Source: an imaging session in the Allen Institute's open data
# A motor cortex neuron that was paid for resting and fired after the drink

For a quarter of an hour, one neuron in a mouse's motor cortex controlled a water spout. The mouse won 72 of 82 trials, and midway through the session the neuron doubled its rate of bursts. That looks like a brain learning to use one of its cells.

Yet the neuron hardly needed to fire. Its resting glow was enough to draw the spout in, and it was most active about three seconds after the water came, when its activity could only delay the next trial. Its neighbours meanwhile followed the spout, the licking and the end of each drink. The session shows what this circuit does when reward is plentiful and only loosely tied to the cell that is supposed to earn it.

## The circuit and the task

Layer 2/3 of motor cortex combines input from sensory cortex and thalamus with its own recurrent activity, and passes the result to the deeper neurons that command movement. A brain–computer interface tests how finely this network can be adjusted, by tying reward to one chosen cell, the conditioned neuron. In the published version of this task, mice raised that cell's activity within tens of trials while most other cells changed little, and brief bursts produced most of the spout's movement (Daie and colleagues, bioRxiv, 2026).

Here, 31 hand-picked cells were imaged 58 times a second, 150 µm deep in the primary motor cortex of a 12-week-old male. Their calcium-dependent fluorescence, uncorrected for light from the surrounding tissue, stands in for firing. The mouse carried a Cas9 transgene, but the records name no gene edit, indicator or cell type. Water restriction had begun three days earlier, so training was probably at an early stage.

After about 100 seconds of imaging without the task, the trials began. Each opened with a tone. The spout then advanced from 7 mm away, at a speed proportional to how far the conditioned neuron's brightness exceeded a threshold. If it arrived within 10 seconds, a lick released water. Three seconds later the spout could withdraw for the next trial, but after a reward it first waited for the neuron to be quiet for a fifth of a second. The gain between brightness and speed was cut twice, to 72% of its starting value near trial 48 and to 51% near trial 72.

Below, a "burst" is a calcium peak at least 30% above the cell's resting level. Response sizes are also percentages of resting fluorescence. Licks were detected only when the tongue touched the spout.

## The neuron's resting glow did most of the work

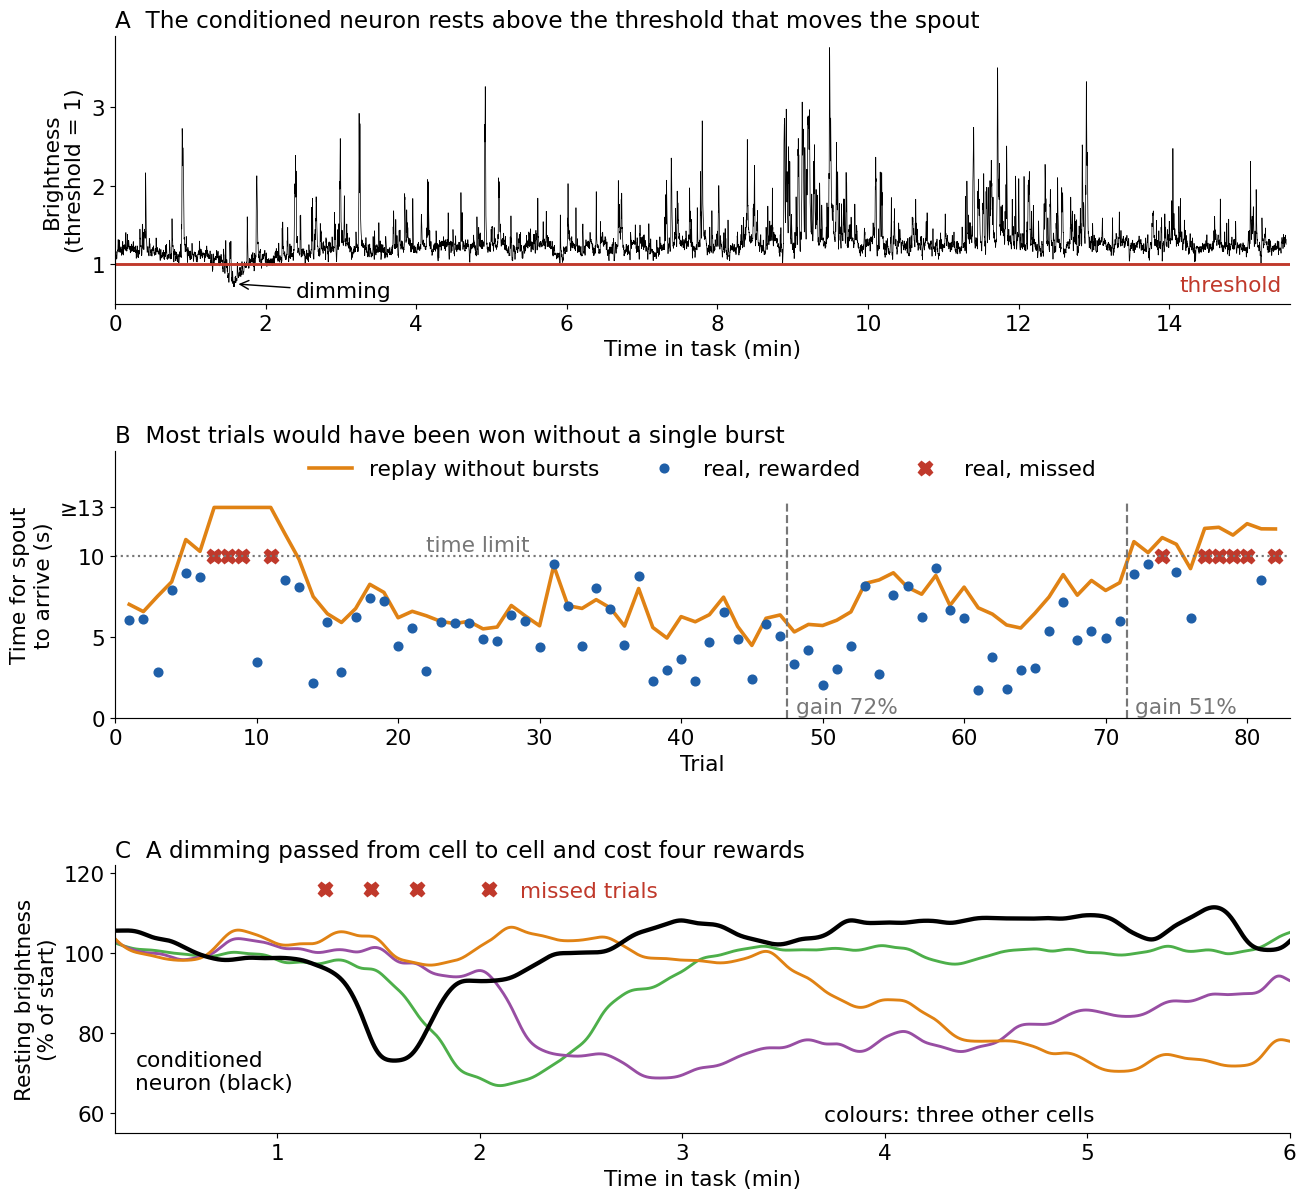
The conditioned neuron rested about 23% above the threshold for most of the session (panel A). Even before the task it spent 95% of its time above that line. The published protocol puts the threshold at the cell's median brightness, which is far more demanding. Here the spout crept forward at about 1.2 mm per second in early trials when the cell produced no burst, and 22 of the 72 rewarded trials contained no burst at all.

Replaying the neuron's trace through the spout's rule reproduces the outcome of 80 of the 82 trials. With the calcium transients removed, the replay still wins 61 to 64 trials, depending on how rest is defined (panel B). Resting fluorescence, which includes background light and any firing too weak to resolve, supplied 69 to 75% of the spout's travel. The neuron's activity from before the task would have won every trial at the starting gain.

Bursts did buy time. Rewarded trials with a burst took a median of 4.7 seconds, against 6.2 seconds without. Apart from an early spell of dimness, only the second cut in gain made rest insufficient, and the mouse then won 5 of 11 trials. For most of the session, therefore, the circuit received nearly the same water whatever this cell did. Any plasticity that depends on a difference in reward had little to work with.

## A travelling dimness cost four rewards

An accident confirmed how much depended on resting brightness. About a minute and a half into the task, the conditioned neuron dimmed by nearly 30% (panel C above) and lay below threshold for about 20 seconds. As its brightness sank and recovered, the spout slowed, and the mouse missed trials 7, 8, 9 and 11, its only failures before the final cut in gain. On three of them the spout stopped so far away that the tongue never touched it. With the lost brightness restored, the replay wins all four.

The dimming moved from cell to cell. Eleven of the 31 cells lost more than 20% of their resting brightness, reaching their low points at different times over about four minutes. The first recovered within about a minute, while the last stayed dim to the end.

The cause was probably optical, perhaps a bubble or speck drifting through the light path. The brain's average position changed by only about a micrometre when the dimming began. No field-wide calcium surge preceded it, as would be expected of a spreading depolarization. The conditioned neuron also went on bursting, and won trial 10 in 3.4 seconds before it had fully recovered. A change in local blood flow cannot be excluded. Whatever the cause, the early improvement in success reflects the return of the cell's brightness and is no evidence of learning.

## The conditioned neuron fired most after drinking

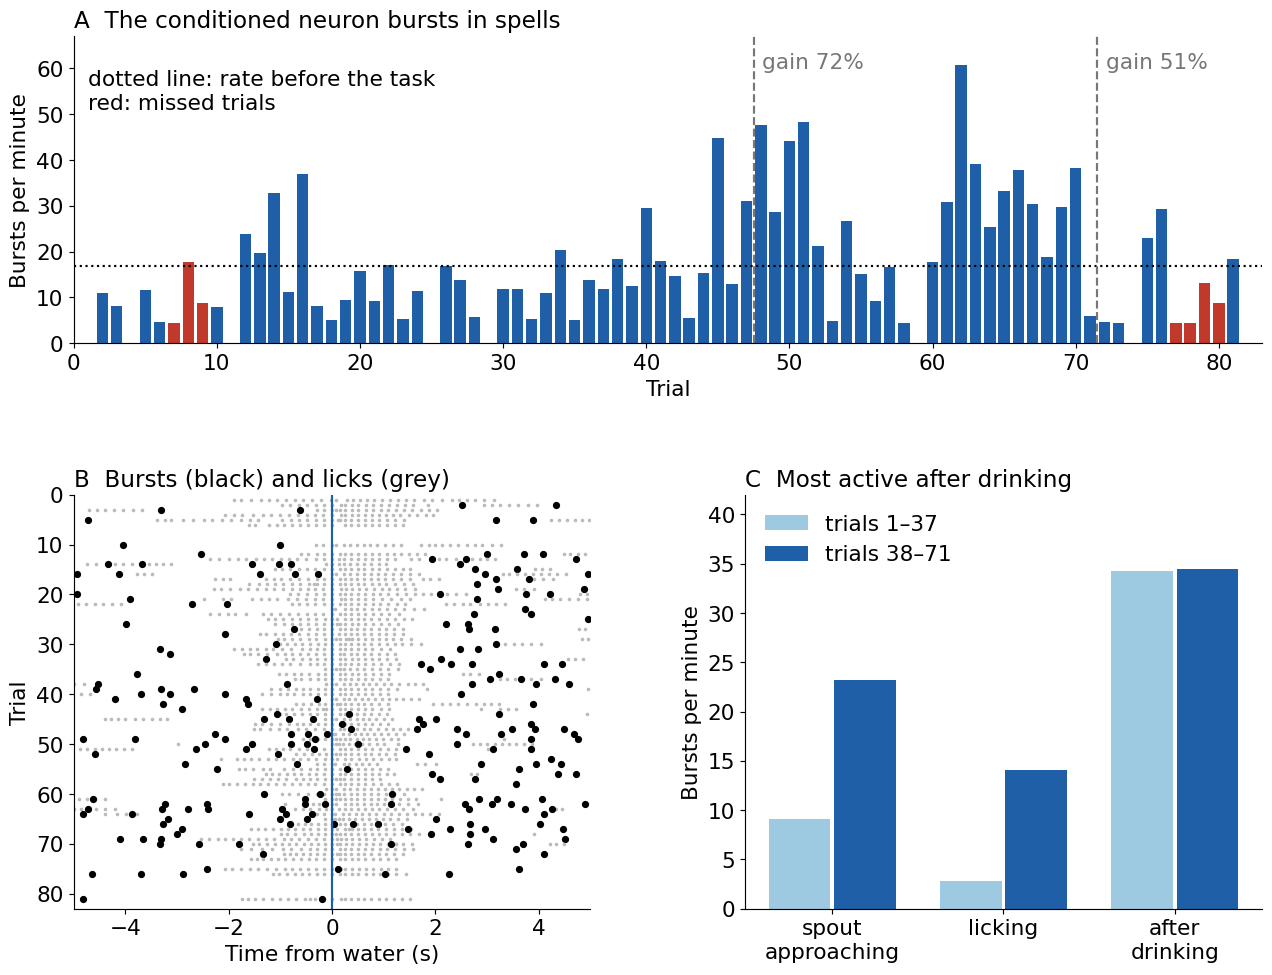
The neuron had a clear place in the trial (panels B and C). It produced about 14 bursts per minute while the spout approached and 8 per minute while the mouse licked. Between 0.5 and 2.5 seconds after the last lick of a drink, it produced 33 per minute. Both the low rate during licking and the high rate afterwards lay outside the range obtained by shifting the bursts in time (p < 0.001). Its average fluorescence peaked 2.9 seconds after the water. The tone evoked essentially nothing.

In all, 137 of its 240 bursts fell in the 46% of the session that lay between trials, when they could not advance the spout. They even carried a small cost, because the spout waited for the cell to be quiet. It withdrew a median of 4.8 seconds after the water when a burst came near the three-second mark, against 3.4 seconds otherwise.

The cell's average also rose just before the spout arrived, which might suggest a final push. But a burst hastens arrival, so arrivals tend to follow bursts even in a cell that ignores the task. Fluorescence in the last half second stood 19% above rest. Replays with the trials started at arbitrary times gave 22%, with a range of 16 to 29%. The spout's rule alone explains that peak.

The firing after the drink has no such explanation. Whether it needs water is unclear. The rate reached 27 per minute after bouts of dry licking, but 28 of those 36 bouts came within seconds of a drink. Two to four seconds after a miss it was only 9 per minute, against 29 after a reward, although the ten misses fell in periods when the cell was quiet anyway.

One plausible mechanism is that the licking network inhibits the cell, which rebounds on release. Against a simple rebound, the first burst after water came no later when the mouse licked for longer (correlation −0.06 across 54 trials). The cell may instead belong to some action that follows drinking, such as swallowing, grooming or a shift of posture. That is a guess, because the video of the mouse's face was not available.

## Its activity doubled, in spells that did not last

The conditioned neuron produced 11 bursts per minute in trials 1 to 37 and 24 per minute in trials 38 to 71 (panel A above). The median trial shortened from 6.1 to 4.8 seconds, even though the gain was cut along the way. The rise began before that cut, so it was not a response to it.

The change was specific to this cell. Its mean fluorescence rose by 6.6% of rest, whereas none of the other 30 cells gained more than 2%. Their activity together predicted only 3% of its moment-to-moment variance, compared with 39% for a typical cell, though part of what those cells share is brain movement. Its own brightness was unrelated to the brain's movement in depth. Neither tissue motion nor a general rise in activity across the field is a good explanation.

The extra bursts filled in the cell's quiet periods. Its rate after drinking stayed at 34 per minute, while its rate rose from 9 to 23 during the approach and from 3 to 14 during licking. A cell that had fired mainly at one moment became available throughout the cycle. A slow increase in excitatory drive, or a loss of inhibition, could do this.

A selective rise is what the published work reports as learning, and it may be learning here. Several observations call for caution. The neuron already produced 17 bursts per minute before the task, so part of the rise was a recovery. Its rate rose between trials too, from 14 to 26 per minute. Much of the increase came in two spells of about 34 bursts per minute, separated by a lull at 11. The boundaries between these periods were chosen after seeing the data.

Above all, the rate fell to 9.5 per minute in the last 11 trials, just when bursts became necessary. Even after the five remaining drinks it was only about 12. The fall began three trials before the first late miss, so failure did not start it. The mouse had not given up either, since it licked on five of the six late misses. Those two and a half minutes may simply have been too short for the circuit to adjust.

The previous trial had little detectable effect. Between trials 13 and 71, a trial with a burst was followed by another 73% of the time, against 56% after a trial without one (p = 0.24). Over the same stretch, one trial's duration barely predicted the next (correlation 0.13, not significant). The correlation reached 0.43 only when the early and late runs of misses were included. The cell began a trial equally active after a miss and after a reward. Its state changed over a minute or so, with no clear step after each success.

## Two neighbours followed the spout

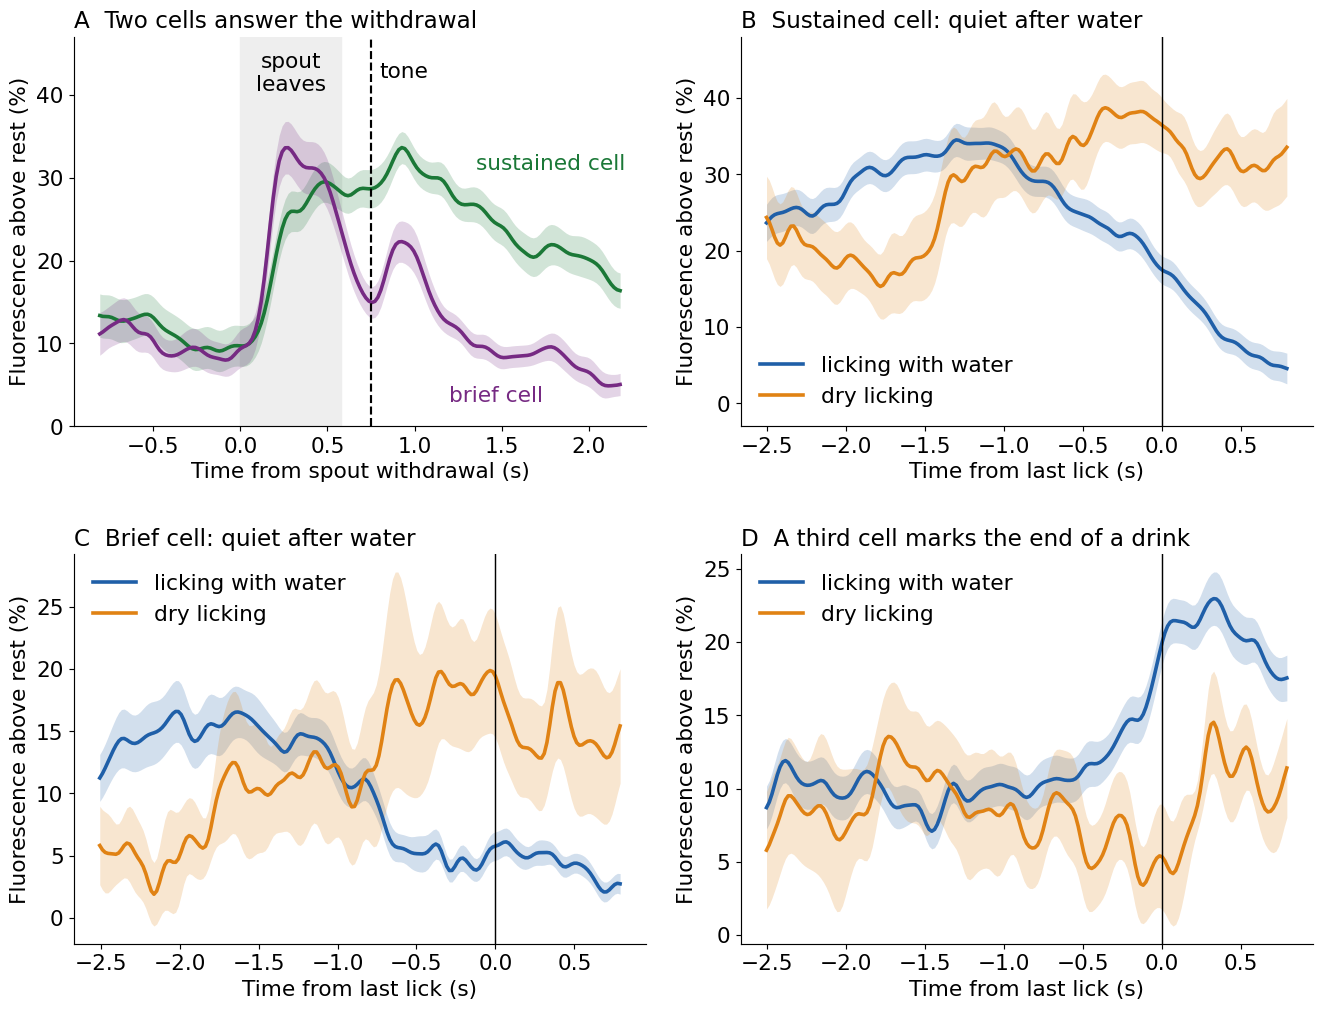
The tone officially opened each trial, but the circuit responded more to the spout's withdrawal, which began about 0.75 seconds earlier. Eleven of the 31 cells brightened reliably within a third of a second of withdrawal. Between two and six did so after the tone, a less certain count because the tone arrived while the earlier responses were still fading.

Most of the responses were only 3 to 5%, but two cells stood out (panel A; shading shows standard errors). A "brief" cell rose by 22%, reached half its peak in 0.17 seconds, and subsided as the spout stopped. A "sustained" cell rose by 16%, reached half its peak in 0.21 seconds, and stayed raised into the next trial. Each rose on about 80% of withdrawals. The responses were just as large on the 51 withdrawals with no lick nearby, and neither cell was much affected by brain motion. Both rose again, by 5 to 7%, as the tone sounded and the spout began to advance.

The brief cell was largely a creature of the task. It produced 3 bursts per minute beforehand and 28 per minute in the first 37 trials. It then declined to 15 in trials 38 to 71, while its resting brightness held steady and it went on answering the withdrawal. This fall, which could be habituation, was as large as the conditioned neuron's rise. Large changes within a session thus also occurred in a cell that had no control over reward.

These cells probably receive touch, sound or vibration from the moving spout, or take part in the mouse's reaction to it. They are candidates for the feedback that could tell the circuit what the conditioned neuron has done. Each rose by about 7% after that neuron's bursts when the spout was free to move, and hardly at all after bursts between trials. The difference was marginal (p about 0.05 for each), so it is only a hint.

## Water switched the spout cells off

Both spout cells were active when the tongue met a dry spout, and water ended that activity (panels B and C above). The brief cell fell halfway to its low point 0.4 seconds after delivery, and the sustained cell after 1.2 seconds.

The end of licking does not account for this. Just after 70 rewarded bouts, the sustained cell stood 10% above rest. After 15 dry bouts well clear of any withdrawal or tone, it stood at 32% (p < 0.0001). The brief cell stood at 4% and 15% (p = 0.005). The sustained cell's difference persisted among bouts of more similar length. Nor was that cell simply following the spout's halt. About two seconds after the spout stopped, it averaged 36% above rest on missed trials and 10% on rewarded ones.

A third cell did the opposite (panel D). It rose around the final lick of a drink and reached 21% above rest, against 10% after dry licking (p = 0.002). That rise occurred at about the time the two spout cells fell quiet, and two more cells behaved much like it.

Several types of motor cortex neuron are known to respond to reward (Lee and colleagues, eLife, 2022). One reading here is that the spout cells are active while the mouse is still seeking water, and that drinking recruits inhibition which turns them off. A simpler reading is that seeking and swallowing use different movements of the face and tongue, and that each cell follows one of them. This session cannot separate the two.

## Three cells were enough to tell the phase of the trial

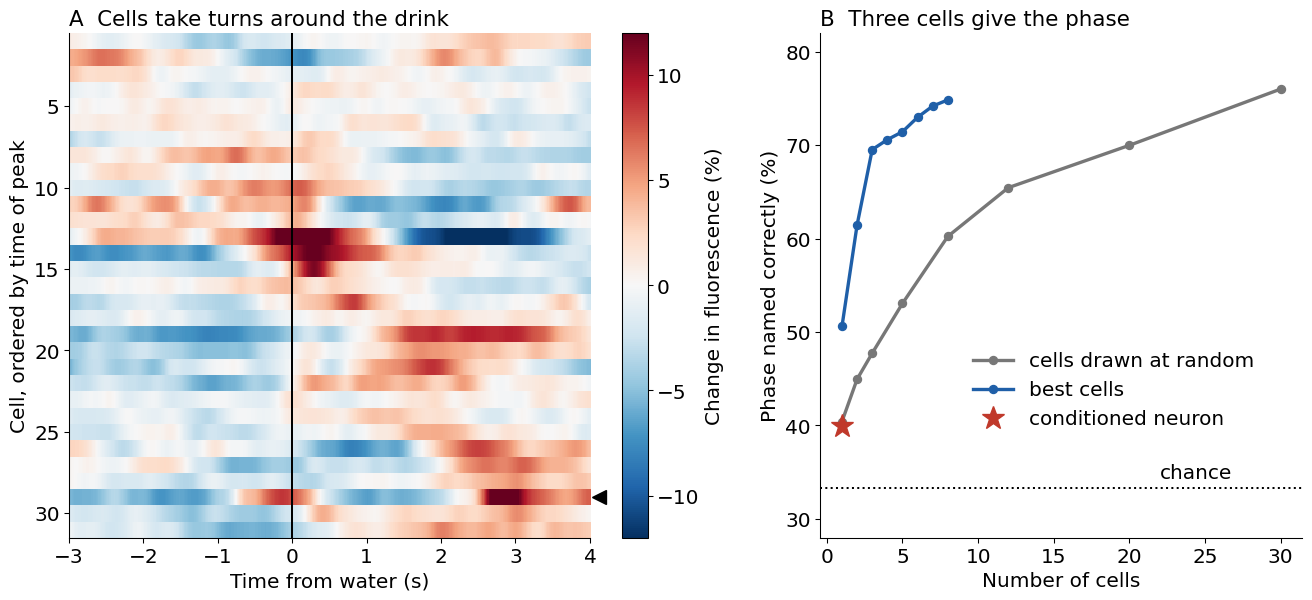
The cells peaked in a repeatable order around each drink (panel A, where the order comes from half the rewards and the colours from the other half). Cells tied to the spout and to licking peaked from about half a second before the water to 0.3 seconds after it. Another group peaked near 1.7 seconds, as licking ended. The conditioned neuron, marked by the arrowhead, was among the last.

A quarter of a second of activity in the other 30 cells identified whether the mouse was waiting for the spout, licking or had just finished drinking. It did so with 76% accuracy on held-out stretches of the session, where chance is 33% (panel B). Three well-chosen cells reached 70%, a level that took 20 cells drawn at random. The same three were chosen every time: a cell active during licking, a cell active after it, and the sustained spout cell. The conditioned neuron alone reached 40%, like an average cell. A few cells with complementary timing, each probably driven by a different part of the action, were thus enough to give the phase. They were not its only carriers, since the remaining 27 together reached 67%.

Some of the field's apparent activity was movement. Licking shifted the brain sideways by 2 to 4 µm, and brain position alone identified the phase with 59% accuracy. Thirteen cells dimmed abruptly at the first lick, which could be either inhibition or a change of focus. The largest pattern shared among the cells, 26% of their variance, tracked the brain's depth (correlation 0.49). Still, accuracy remained 68% after discounting motion, which was measured only once a second, and 72% using only the 12 cells least sensitive to depth. The main sequence is probably neural, although the small responses should not be trusted individually.

## What the session adds

In this one mouse, a handful of layer 2/3 cells kept an account of the spout, the licking and the drink. The conditioned neuron had a place in that account from early in the session, just after drinking. For several minutes it fired outside that place as well, then subsided when the task at last required it.

Whether reward caused those spells remains open. With no measure of pupil or body movement, a change in the mouse's arousal or behaviour that happened to engage this one cell is as plausible as a change in its synapses. The firm result is that an 88% success rate said very little about the mouse's control of the neuron.

